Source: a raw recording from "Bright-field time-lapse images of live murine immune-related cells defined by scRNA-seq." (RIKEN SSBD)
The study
The depositors filmed single live mouse cells, then isolated each with an automated cell picker and assigned its type by single-cell RNA sequencing. One set covers three cell lines (T cell, leukemia, hematopoietic progenitor), imaged as a mixture (inferred from the file name); the other covers primary blood CD4+ T, CD8+ T and B cells.

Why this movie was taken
It is one of many recordings in a collection pairing label-free movies with sequencing-defined cell types; it was not chosen for a particular event. This cell was typed as the hematopoietic progenitor line. Greyscale bright field, Nikon Ti2-E, 20x, one focal plane: brightness is optical contrast and depends on focus, not a reporter. There are 30 frames, 1 min apart (0 to 29 min), none dropped or averaged. The single panel is a 32 x 32 µm crop, enlarged 4x to 0.08 µm per pixel, with fixed contrast. It appears re-centred on the cell in each frame (inferred), so travel cannot be read and neighbours or debris may shift. Any other cell in view is of unknown type. No treatment, stimulus or control is recorded; medium, temperature and substrate are unknown.

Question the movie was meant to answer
What do the outline, size and internal texture of a live cell of this type look like over 29 min, and do they change?

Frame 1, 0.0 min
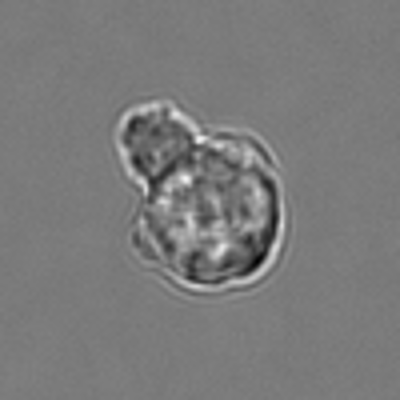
The cell is a mouse hematopoietic progenitor-line cell, a suspension-type blood precursor held in shape by a thin actomyosin cortex under its membrane. In such cells, myosin puts the cortex under tension and internal pressure pushes back; where the cortex weakens or detaches, the membrane balloons into a bleb, which normally regains a cortex and retracts within a minute or two. Growing cells of this kind usually have a large nucleus and a thin rim of cytoplasm rich in mitochondria and vesicles. Without labels, contrast here comes only from refraction and focus, so organelles cannot be named. The movie asks how stable this architecture is over half an hour.

At the start the cell is far from a plain sphere. Its body, about 12 µm across, carries a rounded lobe roughly 6 µm wide, joined at a constricted neck. Shallower, pale bulges lift from the flank below the lobe and from the opposite shoulder, and look like blebs with little organelle content. The large lobe is granular, so it probably holds cytoplasm and organelles: a big protrusion or uropod-like lobe. The dark line across its neck also allows a smaller attached cell or fragment. The sharp, continuous outline and textured interior suggest an intact cell. Whether the lobe is retracted or reshaped will help decide.

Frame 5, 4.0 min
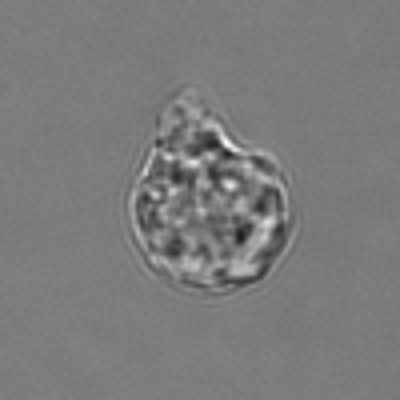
The cell is travelling and remodelling its surface from minute to minute while one large protrusion trails behind it. Faint fixed features of the background slide past, so the cell moves about 12-14 µm a minute from 1 to 4 min, with the protrusion pointing nearly opposite to the travel. A crawling leukocyte with a rear uropod looks like this, and cultured human CD34+ progenitors are known to form uropods (PMC2794375). A weakly attached cell carried by a current, with its knob dragging, would look the same.

The lobe persists through all four minutes, longer than a typical bleb. Its neck is narrow at 2 min and broad by 3 min, and at 4 min the rounded knob has become a tapered, granular cone merging into the body. The dark line across the neck is no longer continuous, which favours a cytoplasm-filled protrusion over an attached cell, though focus also shifts. Other recorded cells of this line put out and withdraw a similar knob, which favours a protrusion further. Myosin tension at the neck may help shape it, but nothing here reports it.

The shallow bulges behave like blebs: those present at the start are gone or reshaped within a minute or two, and others appear on different flanks, most recently beside the cone. The body stays about 12 µm across, so there is no sign of swelling or collapse. Between 3 and 4 min the protrusion shifts about 35° around the body, by turning of the cell or movement along its surface.

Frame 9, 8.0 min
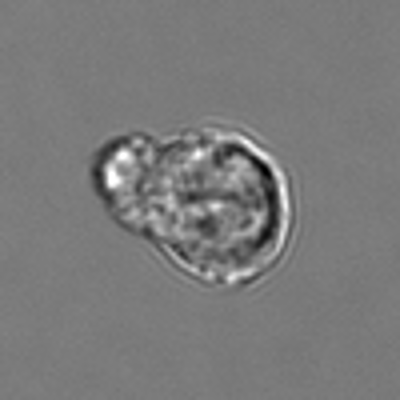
The cell keeps its single trailing protrusion, but the protrusion's outline differs every minute. Cytoplasm moving in and out as cortical tension changes would do this, and so would a changing view of a fixed shape as the cell turns. The cone becomes a blunt finger at 5 min, then a squarish knob about 7 µm wide by 6 min. At 7 min it merges broadly with the body into an elongated cell indented mainly on one side, and by 8 min it is a compact knob about 5 µm across. The open, granular neck at 7 min again favours a true protrusion over an attached cell. A boundary across the neck at 6 min shows that the earlier line can return, so its loss alone was weak evidence.

The cell keeps travelling in nearly the same direction, about 7-12 µm a minute, with the protrusion on its rear half throughout. Free rolling over such distances should carry the knob beneath the body, so for now the cell probably slides or crawls more than it rolls. Between 6 and 8 min the long axis still swings about 60°, by turning or by the protrusion moving around the body. The knob's bright centre and dark rim suggest it now lies at another focal height, which makes its size uncertain.

The bleb beside the cone has retracted by 5 min, and the flank opposite the knob is smooth at 8 min, so blebbing is local and transient.

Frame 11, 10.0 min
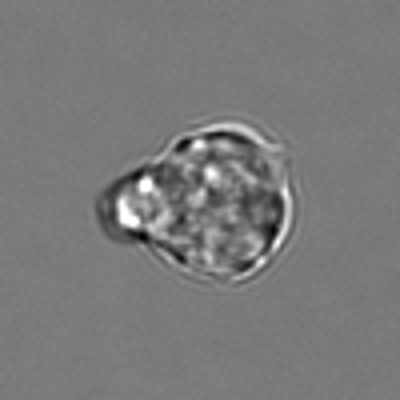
The protrusion itself blebs while the cell almost stops. Between 8 and 9 min the body moves less than 1 µm and the knob holds its direction, so turning explains little of what changes. The knob is now sharply notched at its neck and carries a smooth, round bulge about 3 µm wide beside its granular part. That even, organelle-poor interior suggests a bleb filled mainly by fluid cytosol, probably where pressure lifted membrane off a weakened cortex. The cortex of the protrusion thus seems as labile as that of the rest of the cell.

By 10 min the cell has moved on about 10 µm, the bulge is gone, by retraction or turning from view, and the protrusion is a broad-based cone again. This second return to a cone favours a dynamic extension of the cell, although a tilted knob overlapping the body could also look continuous with it.

The bright structures near the tip fade at 9 min and return at 10, more likely a change of focal height as the protrusion rocks than new organelles. Small bulges elsewhere also turn over: those on the body at 9 min are lost or reshaped, and a pale, angular one now stands on the shoulder opposite the cone. The body stays about 12 µm across, with no sign of overall swelling.

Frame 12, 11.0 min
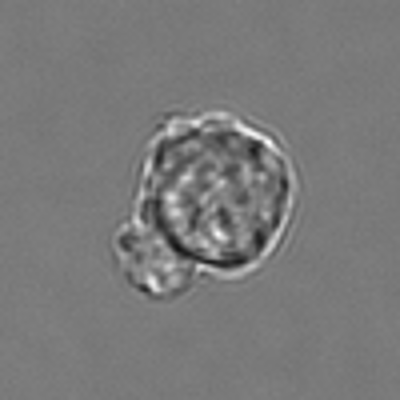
The cell has changed back from a broad-based cone to a near-round body with a separate knob, probably because it turned as it travelled about 19 µm in the minute, with cortical tightening around the neck as a possible contribution. The granular knob is about 6 µm wide and has swung roughly 40° around the body, losing the bright structures near its tip, as expected if turning changed its focal height. A dark arc now completes the body's round contour across the neck. This could be a constricted cortex, the edge of a large nucleus, or the border of an attached cell; a knob seen partly overlapping the body would also show such an edge.

A pale rim about 1 µm thick runs down the flank to the knob, probably organelle-poor cytoplasm or lifted membrane. The angular bulge has gone and two small blebs stand on another part of the surface, so local blebbing continues without overall swelling.

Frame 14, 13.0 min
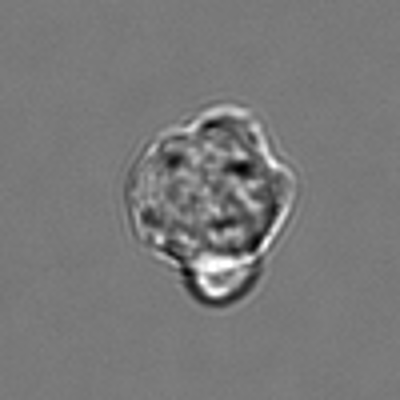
The cell's surface now bulges at several places while the protrusion is reworked and swings to a new side. At 12 min the knob has widened to about 7 µm, with a lobed margin and a smoother interior, and a second, smaller bulge has formed between it and the body. That bulge opens into the body's granular cytoplasm without a clear boundary, so at least this part is probably an outgrowth of the cell; a dark line beside the main knob still leaves attachment possible.

By 13 min the cell has moved about 26 µm. The neck bulge is no longer distinct and the knob shows as a smooth cap, about 60° further round, so the cell has probably turned as it moved. The cap's bright centre and dark rim recall 8 min: it has probably tilted to another focal height, and its shorter profile need not mean retraction.

Opposite the knob, the body carries a broad, rounded bulge about 5 µm wide, with texture at its base, and a smaller angular one beside it. These probably mark locally weakened cortex into which cytoplasm is being pushed. The slightly wider outline fits these bulges or rolling, without requiring overall swelling.

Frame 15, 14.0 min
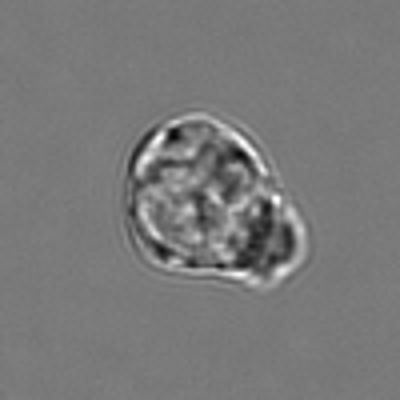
The cell now shows a smooth contour over most of its body while its protrusion appears as a short, broad, granular shoulder, most likely because it turned again while travelling about 22 µm. Both bulges seen a minute ago are gone from the outline. Turning could have taken them out of profile; retraction as actomyosin rebuilt under the membrane would look the same, and fits the minute or two that blebs need to retract in other cells (PMC4632591).

The protrusion has swung about 50° around the body and is again dark and granular, about 7 µm wide at its base. For the first time it leans toward the front of the travelling cell, so it no longer trails as a fixed rear would. Its return of texture supports the view that the smooth cap at 13 min was a tilted, out-of-focus knob that had not lost its contents. The outer edge now runs almost straight from body to protrusion on one side, favouring shared cytoplasm, but a dark, grainy band across the base could be crowded organelles or a remaining boundary, so attachment is not excluded.

On the flank away from the protrusion, a curved inner line lies about 1 µm beneath the membrane, possibly the edge of a large nucleus. The body stays about 12 µm across, without swelling.

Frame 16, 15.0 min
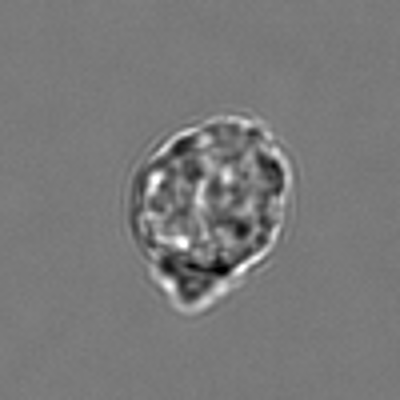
The cell has pulled in its protrusion or turned it partly out of profile: the broad shoulder is now a short, pointed cone, about 6-7 µm wide at its base and 3-4 µm long. Contraction of the protrusion's cortex could push cytoplasm back into the body, which looks rounder and about 12-13 µm across. Rolling could give the same appearance, with part of the protrusion hidden above or below the body. The cone has swung about 65° around the body and the internal texture is rearranged throughout, so some rolling is likely.

The cone's sides run into the body without a notched neck, again favouring an outgrowth of the cell. A sharper dark band nevertheless crosses its base along the body's round contour, and could be a nuclear edge, crowded organelles or the border of an attached fragment. The inner arc seen a minute ago is no longer clear, so its reading as a nuclear edge remains unconfirmed. No large new bleb appears; only the far shoulder is slightly uneven.

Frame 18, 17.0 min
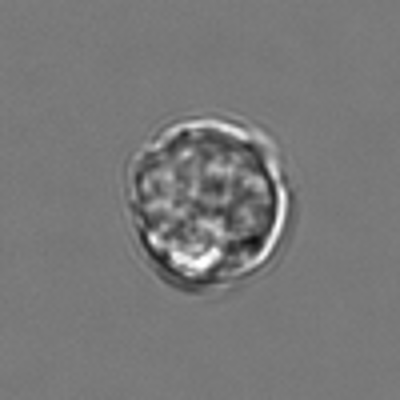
The cell now shows no separate protrusion for the first time: it has either drawn it in or turned so that it lies above or below the body. At 16 min, after about 25 µm of travel, the cone has become a blunt, granular knob about 4-5 µm across, shifted roughly 35° around a body that tapers toward it. The knob's grainy interior runs into the body without the dark band seen at 15 min, favouring shared cytoplasm. By 17 min the cell has moved another 16 µm or so and the outline is nearly round, about 13-14 µm across.

Cortical contraction could push that cytoplasm back within a minute, but a bright crescent with a dark outer rim now lies near the knob's last position. It recalls the knob at 8 and 13 min, so a tilted protrusion overlapping the body is at least as likely as retraction, and fast travel makes turning easy. Whether a knob reappears will help decide.

Low, pale bulges on both shoulders opposite the crescent are probably shallow blebs, so the cortex remains locally active without clear overall swelling.

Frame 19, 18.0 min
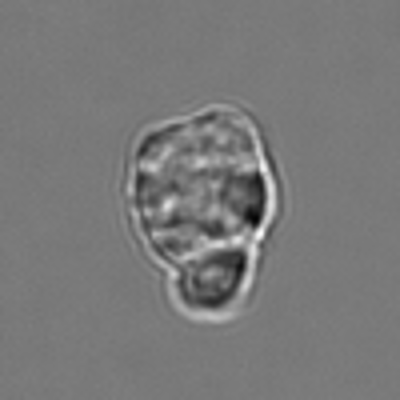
The knob is back in profile close to where the bright crescent lay at 17 min, so it had most likely been tilted above or below the body and turning has brought it out again; the cell travelled about 21 µm in this minute. Full retraction followed by regrowth of a knob about 6 µm across within a minute is possible, but less likely. The 17 min suggestion that it had been drawn in is therefore weakened.

A nearly continuous bright line now separates knob from body, joining the outer rim on both sides, and the knob has a dark interior with its own inner contour. The junction is still about 6 µm wide, so a tight cortical constriction alone explains this line poorly. A knob overlapping the body, at a different height, could show such an edge. A small attached cell or large fragment could too, but similar boundary lines cross the knob's base in another recorded cell of this line whose knob later flattens into the body, so the line is weak evidence for attachment.

The body has become angular and only slightly narrower, about 12.5 µm instead of about 13 µm, with a broad, granular bulge opposite the knob. A changed view could explain this without contraction.

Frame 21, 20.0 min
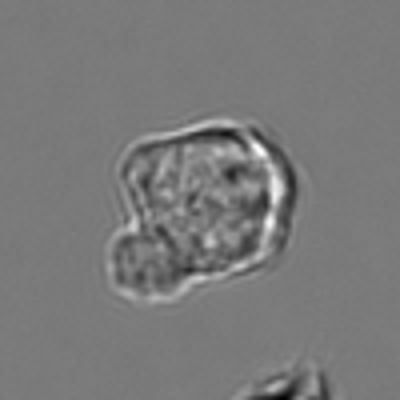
The cell keeps its knob and shows a more open junction with the body, then begins to lift or bulge the surface on the opposite side. At 19 min the bright dividing line is largely gone and grainy material runs through a junction about 6 µm wide, as expected for shared cytoplasm. By 20 min the knob is round and granular, about 6 µm across, with a dark arc partly restoring its inner contour. The boundary therefore comes and goes, as it would with a changing view, though overlap still leaves attachment possible.

The cell travels about 10 µm in the first minute and 16 µm in the second, and the knob swings about 50° around the body, more of it in the second minute, so turning probably goes with the travel. The edge of another cell, of unknown type, comes into view at 20 min without touching.

The body rounds at 19 min, then turns angular. A cap nearly 2 µm thick, with a bright inner edge and dark outer rim, now lies away from the knob: probably a shallow bleb, or surface tilted out of focus. Since the knob is visible elsewhere, the similar crescent at 17 min was not by itself evidence of a hidden knob.

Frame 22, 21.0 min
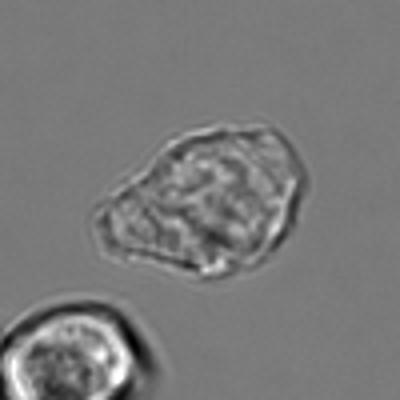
The cell passes a stationary neighbour and now looks like a broad taper, its knob no longer set off from the body. The notches on both sides have gone, and nearly straight flanks run from the body to a blunt tip about 4 µm wide. The whole cell is about 17 µm long, much as before. Either the neck relaxed and cytoplasm spread through the junction, or the cell turned and hid the notches, since the tip has swung about 20-30° around the body. Grainy texture continues into the tip with only short, broken dark lines, which favours an outgrowth of the cell over an attached fragment, although overlap is not excluded.

The cap opposite has thinned and its bright inner edge has shortened, as expected for a retracting bleb or a surface returning to focus. Beside it, a paler, angular corner may be organelle-poor cytoplasm or a new shallow bleb.

The rounded neighbour, of unknown type, whose edge was in view a minute ago, lies nearby without touching. It keeps its place relative to the faint fixed background while this cell moves about 16 µm past it, so this cell is the one that moved. A neighbour at rest beside a moving cell suggests that this cell adheres weakly or not at all.

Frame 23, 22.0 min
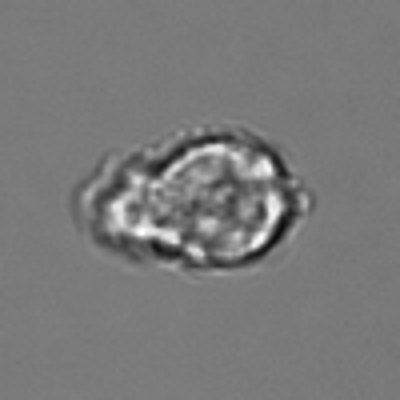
The cell has most likely shifted in height, perhaps lifting or rolling as it travels about 15 µm, while keeping its tapered shape. A bright inner band with a thick dark outer rim now follows most of the outline, where the rim was thin a minute ago. A change this widespread points to focus, so the blurred interior is not evidence of reorganised organelles. A cell that can change height this much while moving is probably not spread on the dish.

The body looks rounder and about 11 µm across. Cortical contraction could contribute, but defocus makes the narrowing unreliable. The broad extension points nearly the same way, again toward the rear of the travelling cell, with a slight notch back at its base and no clear wall across it, which fits continued shared cytoplasm. Faint, scalloped edges around the extension and a tiny pale projection at the opposite pole may be small blebs.

The neighbour has been left behind. It had this same bright-rimmed look, but the view has continued along the cell's previous course, away from the neighbour, so this is still the original cell.

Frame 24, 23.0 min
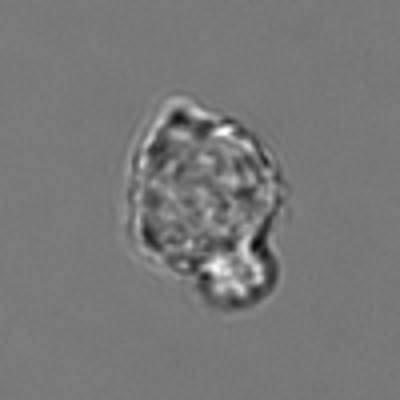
The cell is again a granular body with a notched knob, most likely because it rolled while travelling about 20 µm; tightening of the cortex around the base may also have sharpened the neck. The knob is about 6 µm wide and has swung roughly 110° around the body, the largest shift in one minute so far, which rolling explains more easily than movement of the protrusion along the surface. A body 12 µm wide that rolled this distance without slipping would turn by about half a revolution. The body's thin rim and fine texture are back at about 12 µm across, supporting defocus at 22 min over real narrowing. The knob keeps a bright interior and thick dark rim, so it probably lies at another height.

Bright, grainy material crosses the roughly 5 µm junction between broken dark patches, which favours shared cytoplasm without excluding overlap. Opposite the knob, the surface rises into a pale-edged corner, perhaps a shallow bleb, and one flank is flattened, so cortical tension is probably uneven.

The knob, which trailed the cell a minute ago, now points sideways and partly forward, so it does not hold a fixed rear position.

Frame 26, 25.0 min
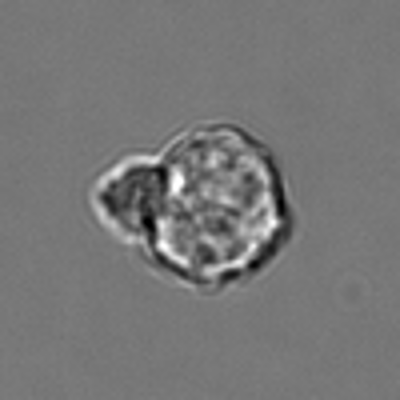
The cell first slims its protrusion, or tilts it partly out of view, then rolls so that it lies on a new flank. At 24 min the knob is about 4-5 µm wide and still points nearly the same way; one side runs straight into the body and the other is sharply notched, so tension around the neck is probably uneven. By 25 min it is a dark, granular cone 6-7 µm wide, about 110° further round. The turning is therefore intermittent, slow in the first minute and fast in the second.

Since 23 min the knob has lost its dark rim and bright interior, while much of the body has gained a thick dark rim. The two have probably exchanged focal heights, supporting rolling and making true width changes uncertain.

Dark edges mark both sides of the neck, but grainy material crosses between them, so shared cytoplasm remains favoured over attachment, though not proven. The corner bulge has gone by 24 min, retracted or turned away, without overall swelling.

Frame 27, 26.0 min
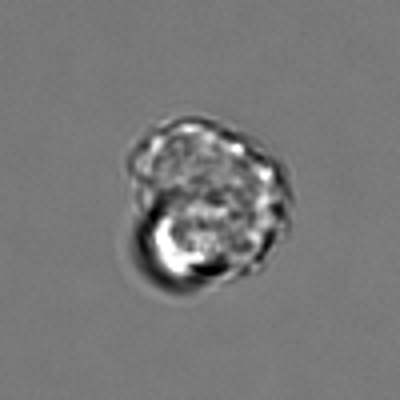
The cell has most likely rolled until its protrusion lies above or below the body, because no separate knob remains in profile. A bright crescent with a thick dark outer rim, about 7 µm across, now bulges from the margin roughly 60° around from the cone's last position. It resembles the view at 17 min, just before the knob reappeared. Unlike at 20 min, no knob is visible elsewhere, so a tilted protrusion is the simpler reading. Contraction that pushed its cytoplasm back into the body remains possible, since the outline is now a compact 13-14 µm, but overlap would give the same outline.

The cortex is also uneven away from the crescent. A pale bulge about 2 µm wide, with little internal texture, stands on the shoulder beside it with a fainter one below, probably shallow blebs. The opposite flank is partly flattened and finely scalloped, perhaps from small blebs or folds. The body's fine granularity persists, without clear swelling or collapse.

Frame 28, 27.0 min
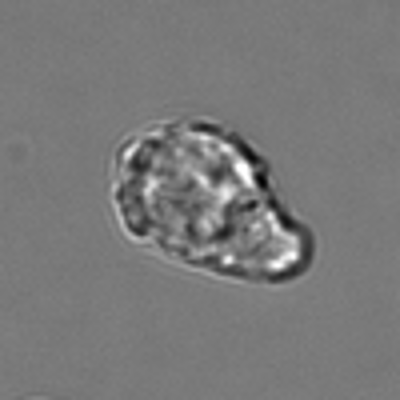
The cell has most likely rolled its protrusion back into profile, now as a broad, granular taper about 5 µm wide at its blunt tip. The whole cell is again about 17 µm long, as at 21 min, so the compact outline at 26 min was probably overlap more than lasting retraction. The taper lies roughly 100° around from the bright crescent, however, so unlike at 18 min its position does not confirm that the crescent was the hidden protrusion; retraction and rapid regrowth remain possible.

One flank runs almost straight from body to tip and the other is only gently concave, as expected if neck tension is low and cytoplasm is shared. Dark patches still trace a broken arc across the base, so a remaining boundary or overlap is not excluded.

At the opposite pole, a lobed cap about 2 µm thick ends in a small notch. It could be shallow blebs or cytoplasm outside a nuclear edge. There is no clear overall swelling.

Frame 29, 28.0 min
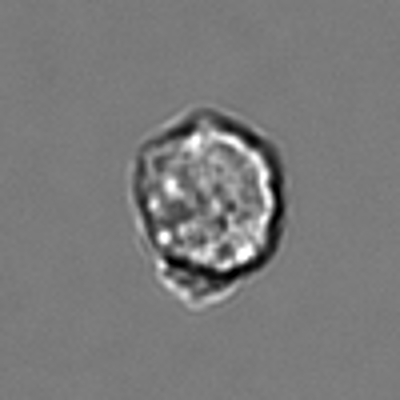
The cell has most likely rolled again, during about 12 µm of travel, leaving a near-round body about 12-13 µm across with only a short, granular cap on one side. The cap is about 7 µm wide and 3 µm deep and lies about 65° around from the taper's last position. It could be the protrusion tilted mostly beneath or above the body, or shortened by contraction. It could also be the lobed cap from the opposite pole at 27 min, which had a similar pale edge and dark interior, now turned to a new flank.

An unbroken dark band, continuous with the body's outer rim, runs across the cap's base where grainy material spanned a minute ago. The pale-edged cap and dark-rimmed body probably lie at different heights, so overlap explains this simply. An attached small cell or fragment is not excluded, but dark lines also cross the knob's base in another recorded cell of this line whose knob later flattens away, so the band adds little weight to it.

Opposite the cap, the body rises to a pointed corner, perhaps a shallow bleb or uneven cortical tension. Its texture remains fine and granular, without clear swelling.

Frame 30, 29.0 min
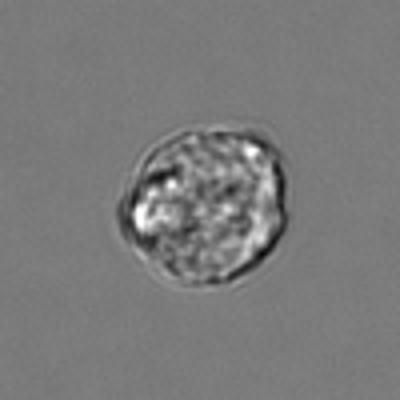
The cell ends the movie compact and nearly round, about 13 µm across, most likely because it rolled again and its protrusion now lies above or below the body. A bright patch about 5-6 µm wide, flanked by short dark edges and a faint outer rim, sits about 75° around from the cap's last position. It recalls the crescents at 17 and 26 min, both followed by a protrusion back in profile within a minute. Cortical contraction could also have pushed the protrusion's cytoplasm into the body, and no later frame can decide; another recorded cell of this line does go from knobbed to nearly round.

The dark band at 28 min is gone and the body's thick rim has thinned, as expected if that band was partly focus. A shallow bulge behind a small notch on the opposite flank may be a bleb.

Over 29 min, then, the cell keeps a granular body of roughly 12-13 µm while its outline changes every minute, without clear swelling or collapse. All this happens on the move: it covers roughly 13 µm in a typical minute along a nearly straight course. A recurring outgrowth on a cell that is carried along and often turns explains this best; an attached fragment is unlikely but not excluded.

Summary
This hematopoietic progenitor-line cell is probably shaped by a contractile actomyosin cortex working against internal pressure, as known from other blood cells. The movie shows only shape and movement, so the molecular part is inferred. At 0 min a granular body about 12 µm across carries a 6 µm granular knob. The outgrowth recurs as a cone (4, 10, 15 min), smooth cap (13 min), knob (18, 23 min) and broad taper (21, 27 min). Faint fixed background features show that the cell travels about 13 µm in a typical minute, almost straight, passing a stationary neighbour at 20-21 min. For the first 10 min the outgrowth trails. Later it points in any direction, with swings of over 100° (22-23, 24-25 min) and changes of focus, so the cell probably begins to tumble. Where no knob is in profile (17, 26, 29 min), the outgrowth is probably tilted above or below the body, although retraction is possible. Pale bulges, probably blebs, form and disappear within a minute or two, matching bleb lifetimes in other cells (PMC4632591). One formed on the knob at 9 min while the cell stood almost still. The body stays granular, without clear swelling or collapse.

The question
The movie answers partly. The outline changes in every frame, between notched (0, 18, 25 min), tapered (21, 27 min) and near-round (17, 29 min). Body size is fairly stable at roughly 11-13 µm, with total length near 17 µm when the outgrowth is in profile. The outlined area stays near 150 µm², varying by about 5%; volume cannot be measured from one plane. Texture stays granular, but its pattern matches from one minute to the next no better than between distant times, even when the cell barely moves (8-9 min). Turning, focus and organelle movement cannot be separated at this frame rate. The knob probably belongs to the cell: grainy continuity (19, 21 min) favours it, and two other recorded cells of this line make and lose similar knobs. The line at 18 min keeps attachment possible. A third cell of the line stays round, so the knob does not define the type.

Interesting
1. A lasting outgrowth. It recurs far longer than a typical bleb lasts. Human CD34+ progenitors can form uropods (PMC2794375), and this one trails at first, but it does not keep to the rear. Confidence in an outgrowth is fairly high; in a true uropod, low. Staining for uropod proteins such as CD43, CD44 and moesin, with membrane and DNA dyes in z-stacks, would test both.

2. Straight travel. The recoverable minutes add up to about 0.34 mm, nearly all in one direction. Three other cells of this line on other plates, one of them round and knobless, also move that way, while a T-line and a leukemia-line cell on this plate number show no such steady drift. Weakly adherent cells carried by a current, or down a slight slope, explain this better than crawling; confidence is moderate. Passive beads and uncropped movies would test it.

3. Turning. Larger swings of the outgrowth tend to go with longer travel, as expected if a carried cell rolls, but the relation is loose and the early minutes show travel without tumbling. A change of adhesion, perhaps a trailing knob that first tethers and then lets go, is a guess. Faster 3D imaging on adhesive and non-adhesive substrates would test it. Shallow bulges show no clear preference for the side opposite the outgrowth.

